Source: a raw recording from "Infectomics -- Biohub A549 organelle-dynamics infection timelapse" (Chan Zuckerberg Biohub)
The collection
Live A549 human lung adenocarcinoma cells carrying fluorescent reporters are filmed over time on Mantis, a label-free and light-sheet microscope, with or without flavivirus, to follow organelles and cell state during infection. For this marker there are 4 uninfected fields (well A4) and 16 Zika virus fields, MOI 5 (well B4). Fields of one well can overlap, so they are not independent replicates.

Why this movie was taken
It is one of the uninfected control fields; no virus or vehicle was added. Left: fluorescence, green = G3BP1 (cytosolic; gathers in stress granules), magenta = pAL17, a viral infection reporter. From general knowledge, not the record, such sensors are anchored in the endoplasmic reticulum and move into the nucleus once cut by the viral protease. Right: label-free phase of the same field, one plane. 67 frames, 30 min apart, from 3 h to 36 h after the other wells were infected (taking the archive's 'hours post perturbation' as the first frame); 0.227 µm per pixel. Fluorescence is a projection that may not span the cells' depth, shown with gamma 0.7 and fixed contrast; bright parts can saturate. Bleaching, drift and focus are uncorrected. The field was not chosen for any event.

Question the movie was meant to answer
Without virus, how do the cells, the distribution of G3BP1 and the location of the reporter behave over this period, if they change at all?

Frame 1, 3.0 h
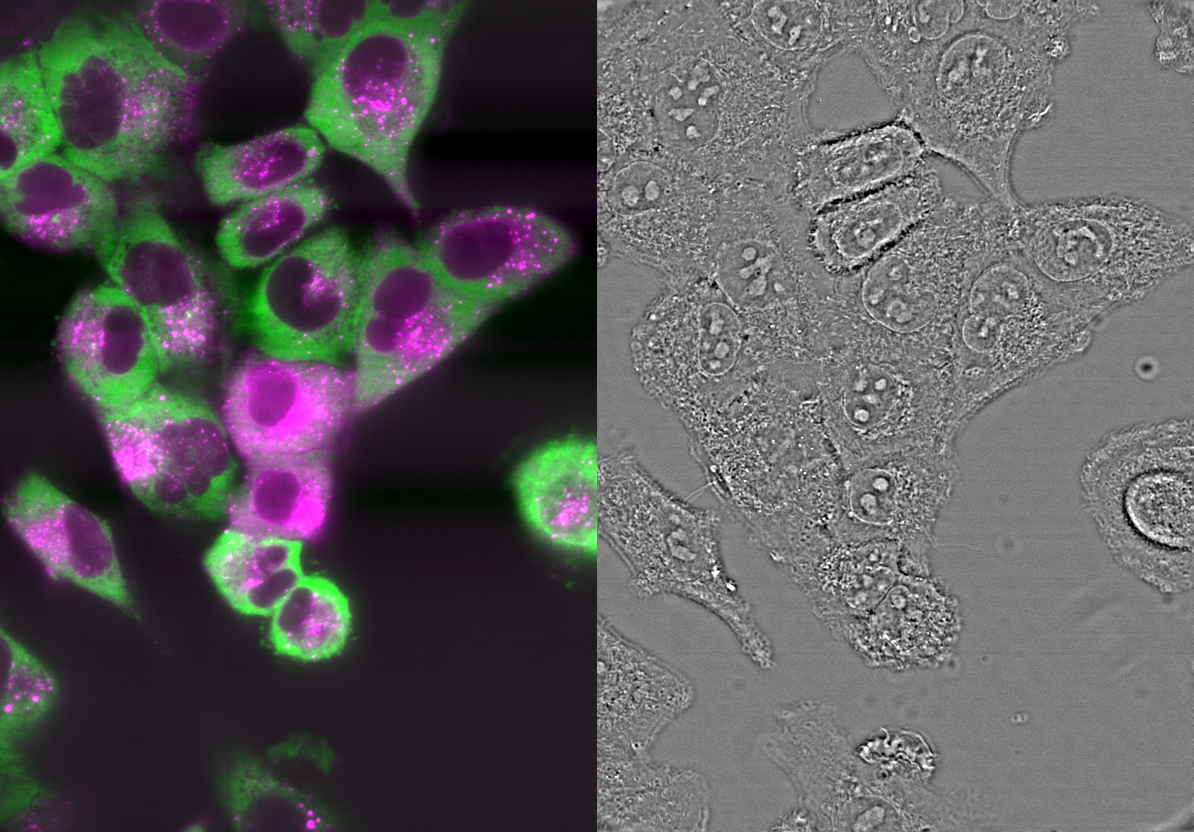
These are A549 cells, an epithelial line from lung adenocarcinoma, growing as a loose island with open substrate around it. G3BP1 is an RNA-binding protein that normally stays dispersed in the cytosol. When stress stalls translation, it condenses with untranslated mRNA into stress granules, a response that flaviviruses are known to interfere with. pAL17 probably works as an ER-tethered sensor whose fluorescent part enters the nucleus once the viral protease cuts it. With no virus here, the field tests how stable both readouts are through growth, division and crowding.

At 3 h the cells look unstressed: G3BP1 fills the cytoplasm smoothly, is kept out of the nuclei, and forms no clear granules. The reporter is also mainly cytoplasmic, leaving nuclei darker, so there is no sign of cleavage. It gathers beside the nucleus as haze and bright puncta; the puncta are not a typical ER pattern and may be reporter in lysosomes or aggregates. Two neighbours carry far more reporter and little visible G3BP1, showing that expression varies between cells before any challenge. Most cells are spread, with distinct nucleoli, and several nuclei are lobed or indented, as is common in cancer lines. Two compact cells lying side by side are probably recent daughters.

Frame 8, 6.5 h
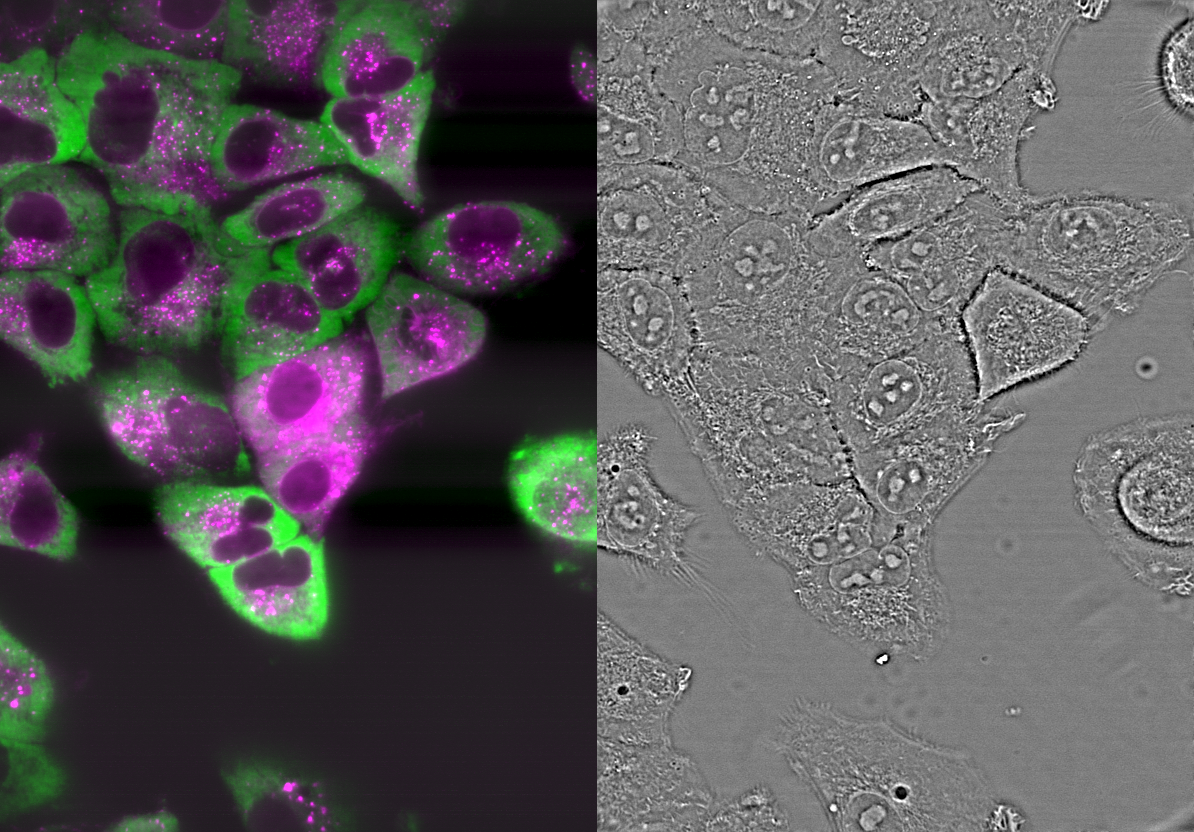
The control cells are actively cycling, and neither readout responds as it would to stress or infection. Two cells divided almost in step: at 4.0 h both were flat with intact nuclei, by 5.0 h they had rounded up, and by 5.5 h each was a pair of daughters, already spreading again by 6.0 to 6.5 h. In the more central one, G3BP1 reached across the former nuclear area at 5.0 h, as expected once the nuclear envelope breaks down, and was excluded again from both daughter nuclei by 5.5 h. Reporter puncta were shared between daughters and lie beside or over their nuclei, some in nuclear indentations; in a projection this is not evidence of cleavage.

A third cell, at the island's right edge, has pulled in its margins and lost distinct nucleoli, so it is probably entering mitosis. The earlier compact pair has elongated and flattened, which fits recent daughters. G3BP1 stays smooth, with no clear granules, and the strong reporter expressers keep darker nuclei.

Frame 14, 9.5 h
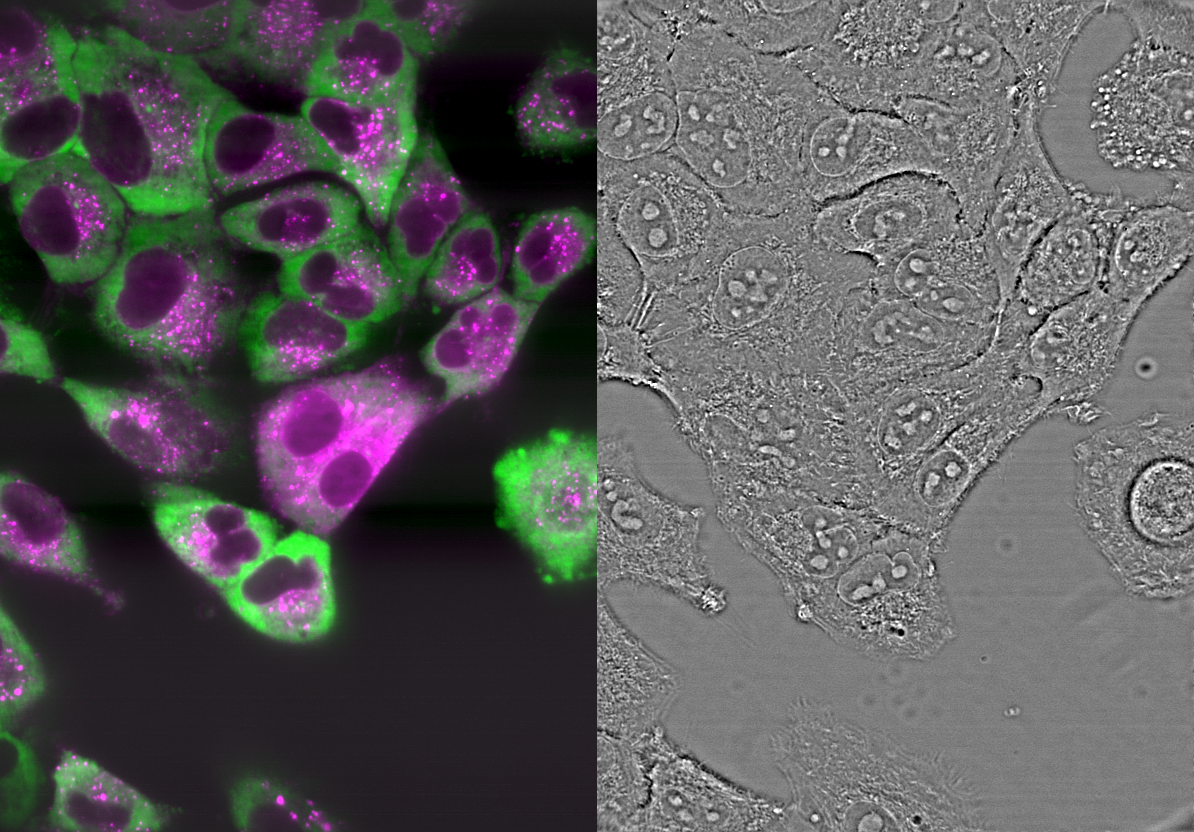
The control cells keep cycling, and both readouts follow the mitotic cycle rather than stress. The right-edge cell judged to be entering mitosis did so: it was rounded at 7.0 h and was two daughters by 7.5 h, which then spread along the island margin. Its neighbour was flat at 8.0 h, round at 8.5 h, a separated pair at 9.0 h and respreading with dark nuclei by 9.5 h.

In that second cell, at 8.5 h, large reporter puncta surround a central zone that excludes them, probably the chromosomes. Both daughters inherit puncta, so these bodies persist through division. At least one daughter of the first division has a markedly lobed nucleus by 9.5 h, so some lobing may arise as nuclei re-form.

G3BP1 forms no clear granules, even in the dividing cells. The isolated bright cell has a changing, lumpy G3BP1-rich margin, more likely thick protrusions or blebs than stress granules. Its domed centre, already present at 3.0 h, has now lasted 6.5 h without division, far longer than the rounding of its dividing neighbours, so it is not simply the mitotic round-up.

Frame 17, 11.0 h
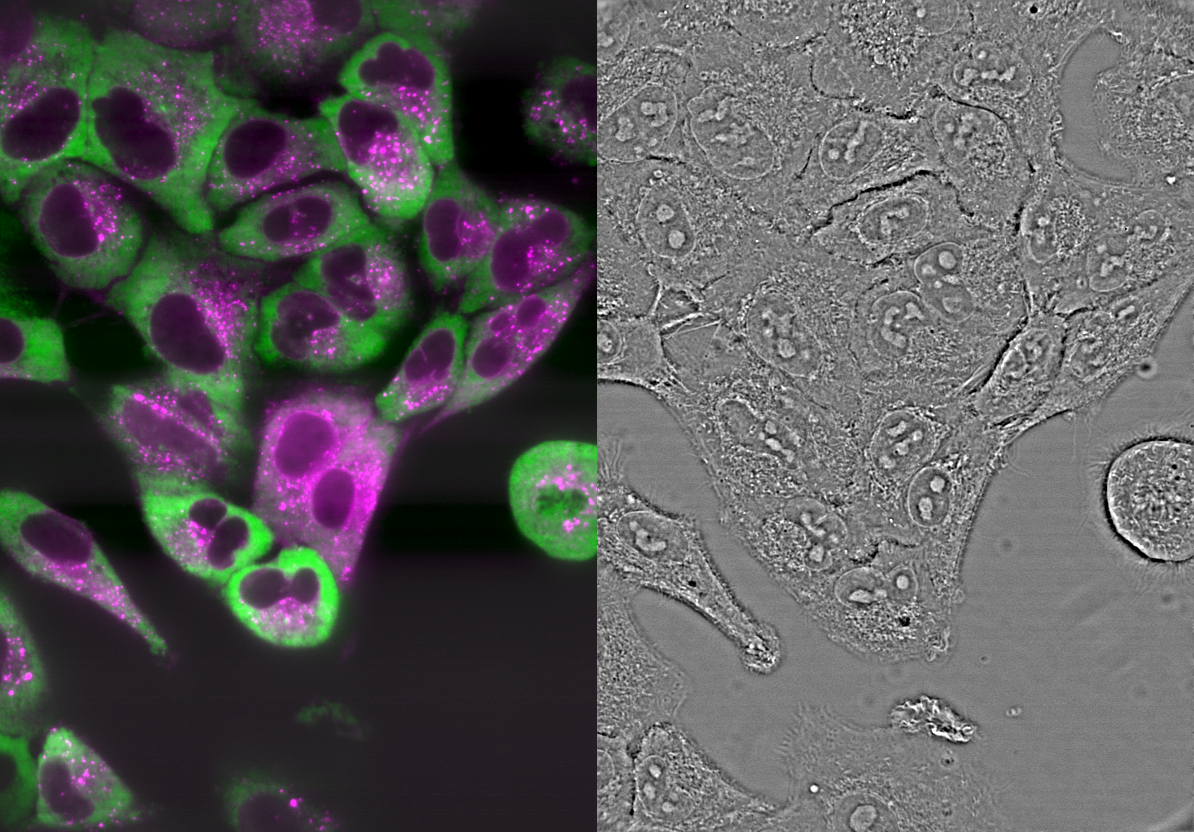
The isolated, G3BP1-rich cell has now entered mitosis. Its lumpy margin smoothed by 10.0 h, its flat skirt had pulled in by 10.5 h, and G3BP1 still formed a ring around a dark nucleus. By 11.0 h the cell is round, with fine retraction fibres outside it, and G3BP1 has spread into the former nuclear area around a darker irregular zone, probably the chromosomes. The envelope therefore probably broke down between 10.5 and 11.0 h. The long-lasting dome before this remains unexplained. The loss of its lumps without granules fits protrusions or blebs.

The young cells at the right edge are rearranging. One elongated and slid between its neighbour and the strong reporter pair within an hour, so contacts in this island are loose enough for neighbours to exchange places. In that cell, thin reporter lines cross the nucleus, as expected if an ER-linked sensor follows folds of the nuclear envelope.

Most interphase nuclei stay darker than their cytoplasm, but not all. In the weak G3BP1 cell beside the strong reporter pair, reporter haze over the nucleus is about as strong as in the cytoplasm around it, and at 10.0 to 10.5 h G3BP1 also overlies this nucleus. Because G3BP1 is not expected inside, overlying cytoplasm is likelier than cleavage.

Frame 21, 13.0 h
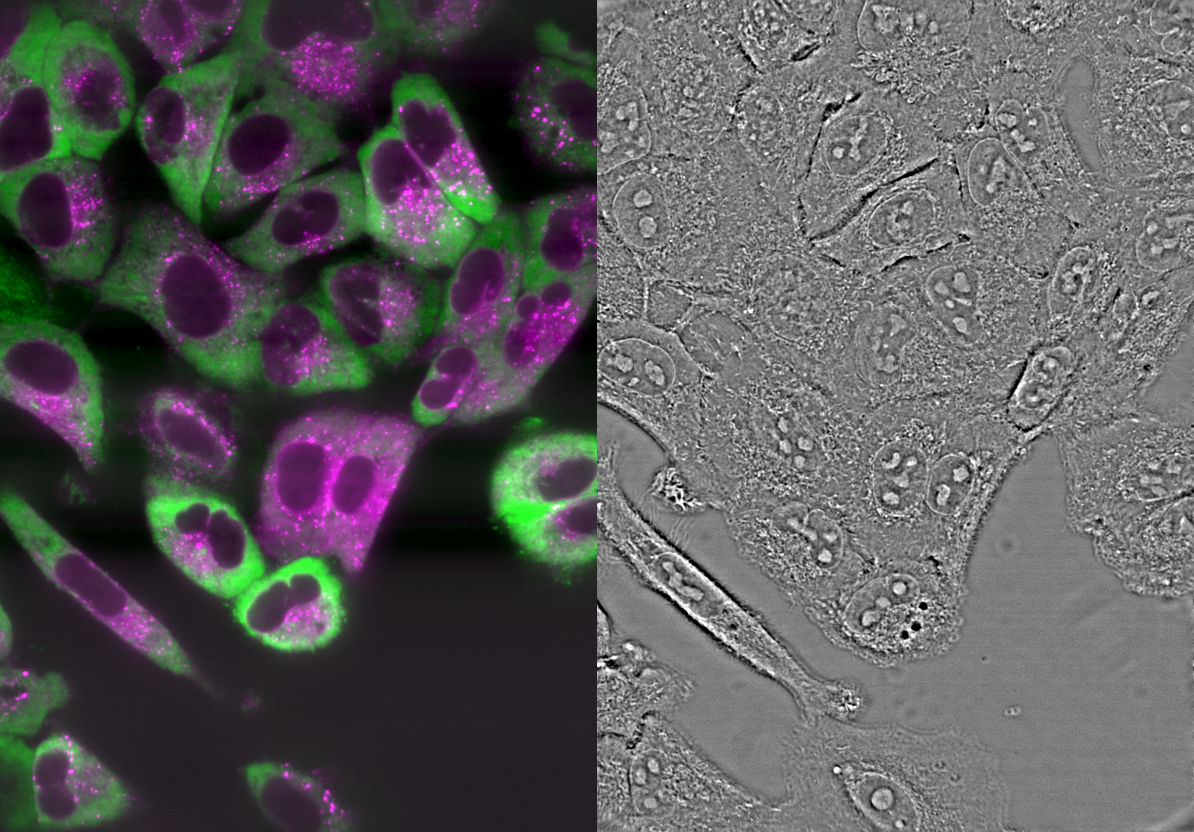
The isolated cell completed mitosis: by 11.5 h it was two daughters whose small, curved nuclei again excluded G3BP1. Both then flattened, and by 12.5 h the pair's spreading edge had reached the island, so division and spreading are closing open substrate.

A second cell, within the sheet, still had an intact nucleus at 11.5 h. By 12.0 h G3BP1 surrounded a ragged dark zone, probably chromosomes after envelope breakdown, and reporter puncta lay around it. The zone was compact at 12.5 h and two daughters had separated by 13.0 h. This cell pulled away from its neighbours but stayed broad, probably because of residual adhesion or crowding.

G3BP1 forms no clear granules, and most interphase nuclei exclude the reporter. The cell with weak G3BP1 beside the strong expressers still shows reporter haze across its nucleus; overlying ER or envelope is likelier than cleavage without virus. The strong pair's nuclei now lie side by side with little visible border. They were two cells with separate outlines at 3 h and a faint border at 9 to 11 h, so this is close packing rather than one binucleate cell.

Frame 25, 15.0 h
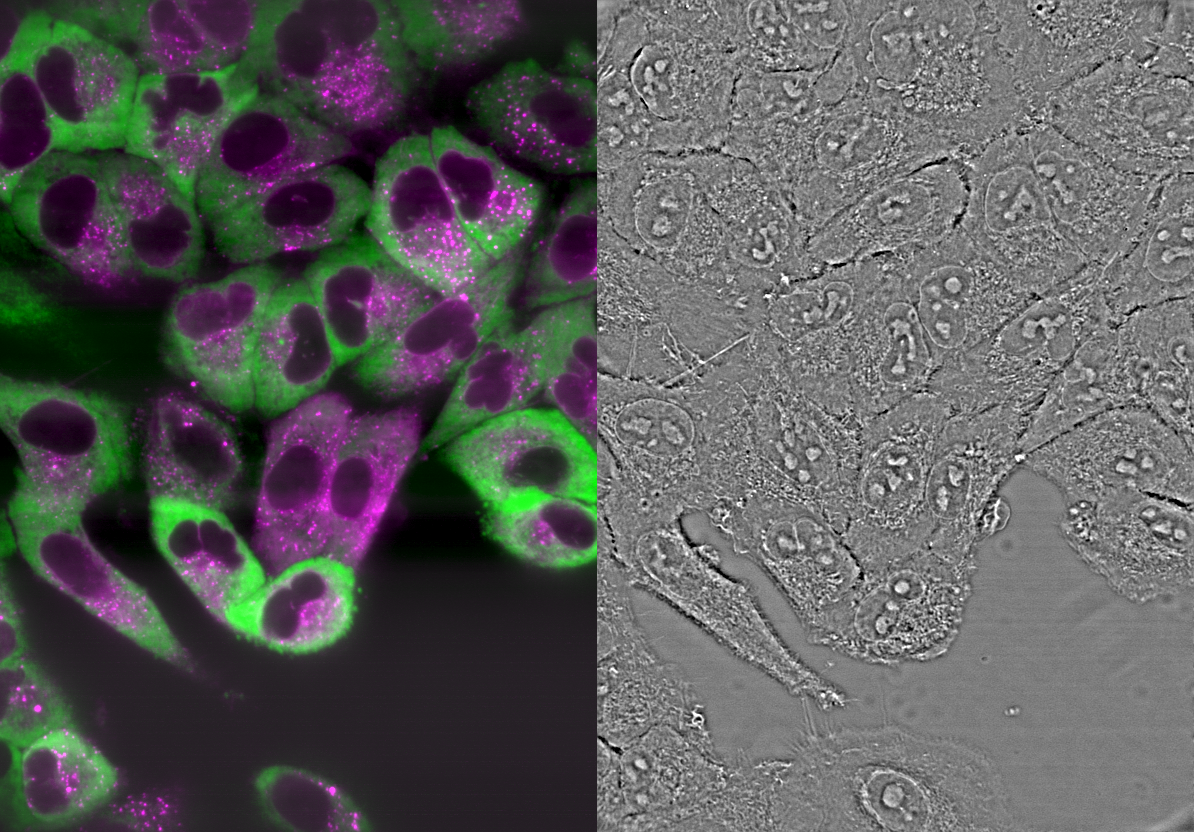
Another cell within the sheet completes mitosis quickly, and its daughters settle among different neighbours. Its large nucleus was intact at 13.0 h; by 13.5 h the cell had contracted onto retraction fibres, with G3BP1 around a ragged central zone, probably chromosomes. Two compact daughters were well apart at 14.0 h, and by 14.5 h both were spreading with G3BP1-free nuclei. Reattachment to surrounding cells probably helps keep the sheet continuous as it gains cells.

The two cells beside this division lose the reporter haze over their nuclei by 14.5 to 15.0 h, leaving thin lines in nuclear grooves. This reversal favours overlying ER or envelope folds over cleavage, although focus may contribute.

One of these two cells holds a single bright G3BP1 focus, about 1.2 µm across, at 14.0, 14.5 and 15.0 h. It lies in the nuclear indentation among the reporter puncta but matches no brighter punctum. One lone juxtanuclear body is unlike the many scattered granules of a general stress response; it may be a small condensate or protein at the centrosome, which this movie cannot decide. G3BP1 elsewhere stays diffuse.

The spindle-shaped cell broadens and meets a neighbour, closing open substrate.

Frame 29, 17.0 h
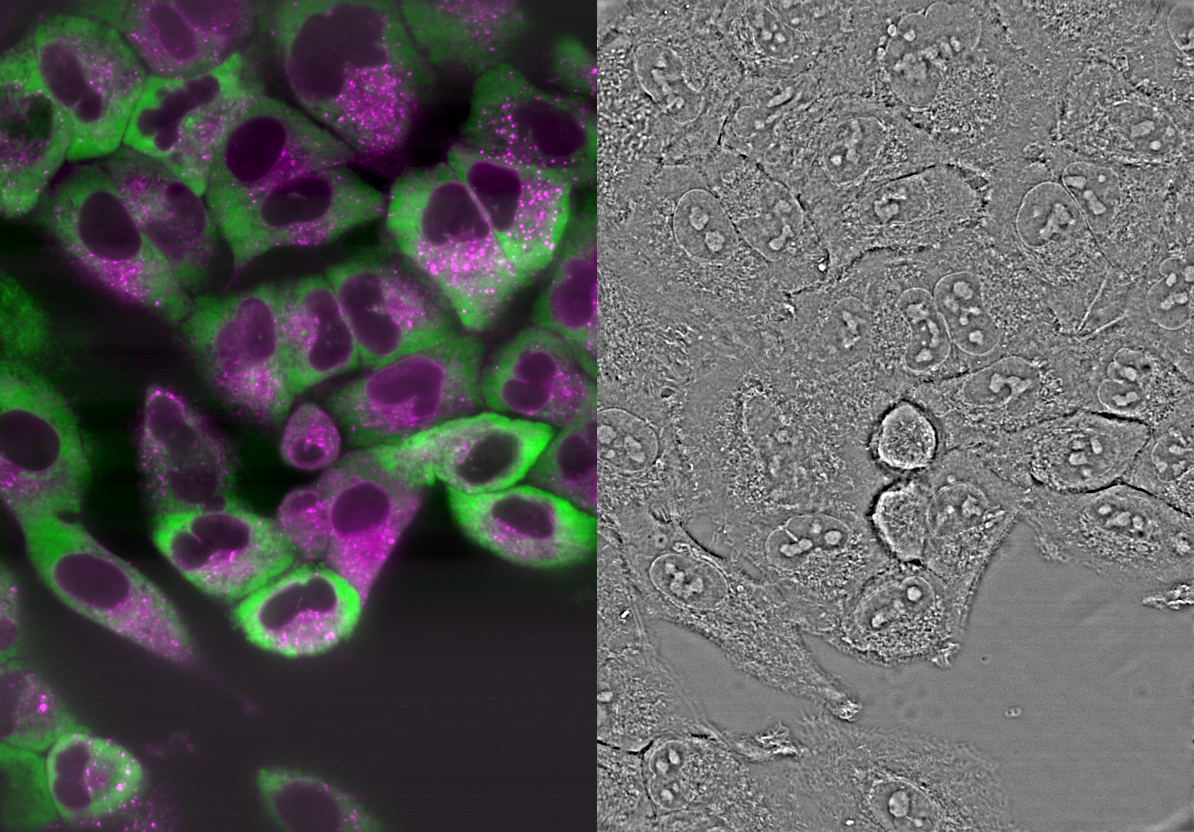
One of the two strong reporter expressers divides while its partner stays in interphase. The dividing cell still had a nucleus at 16.0 h as it pulled in its sides. By 16.5 h it was an upright oval with a plate, probably metaphase chromosomes, across its long axis, and by 17.0 h two compact daughters had separated along that axis. Its elongated shape probably helped orient the spindle. At 16.5 h the reporter was cleared from the middle and bright in patches near the cortex, as expected if ER membranes are pushed away from the spindle.

The strong G3BP1 cells left droplets outside their margin at 15.5 h, probably membrane-bound remnants of retraction rather than stress granules. One then extended a protrusion to the remaining strong expresser. The lone G3BP1 focus beside one central nucleus is still there through 17.0 h, in focus in most frames, without further foci joining it, so it is long-lived but still not a spreading stress response.

At the upper left, a nucleus turned ragged by 17.0 h, possibly entering mitosis. Some nuclei still carry reporter haze, most clearly a grooved one just above the division, so this control has a nonzero nuclear baseline.

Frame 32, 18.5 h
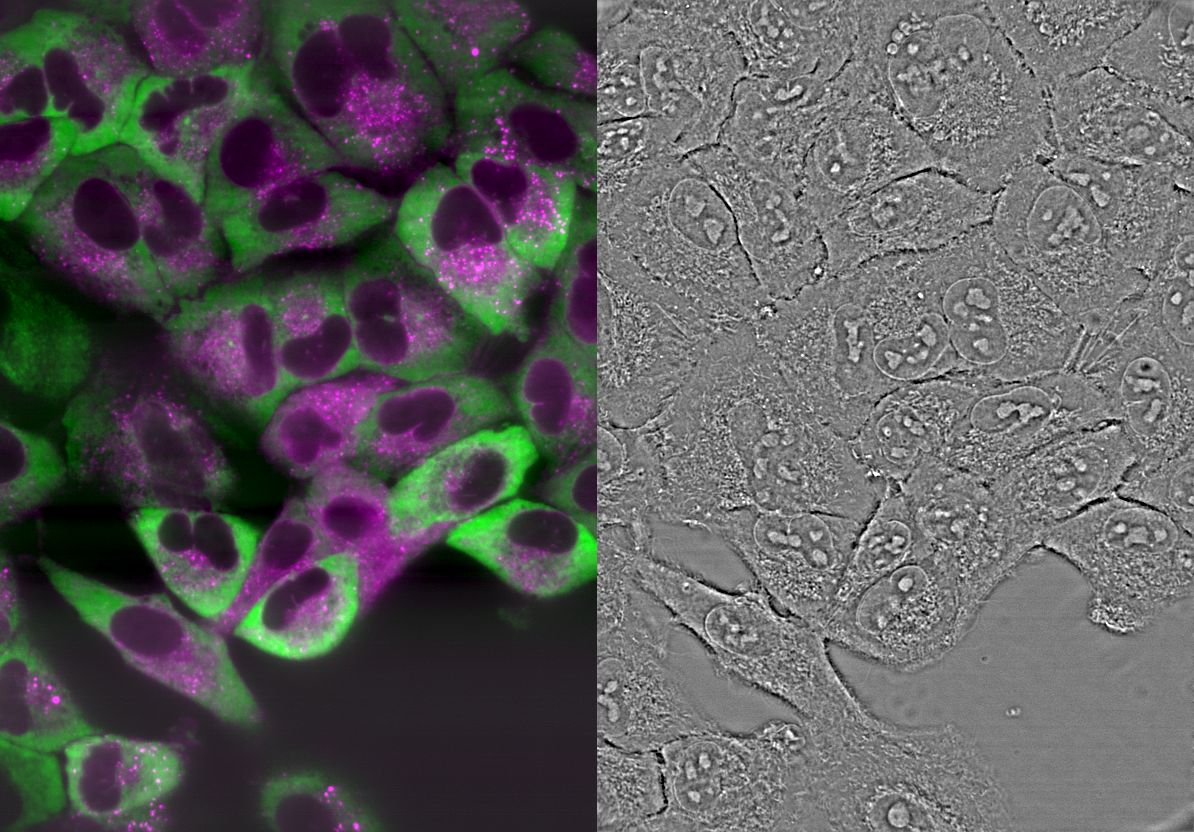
The daughters of the strong reporter expresser re-enter interphase and rejoin the sheet. Their small nuclei exclude the reporter by 17.5 h, as expected once envelopes have re-formed, and both cells have flattened by 18.5 h. One settles against the cells above, while the other extends a thin process between two strong G3BP1 cells to the spindle-shaped neighbour. High reporter expression, inherited by both daughters, evidently does not prevent division or reattachment.

The upper-left cell with the ragged nucleus was indeed in mitosis: by 18.0 h it was two cells with G3BP1-free nuclei.

The grooved nucleus and the hazy one in the sheet above it are darker by 18.5 h, the latter also narrower. This second reversal makes overlying ER, nuclear shape or focus likelier than cleavage, so the nuclear baseline I noted fluctuates. The lone G3BP1 focus persists at 18.5 h, 4.5 h after it first stood out, while G3BP1 in other cells stays diffuse. The spindle-shaped cell pulls away from its left-hand neighbours, reopening a small gap, so substrate closure is not one-way.

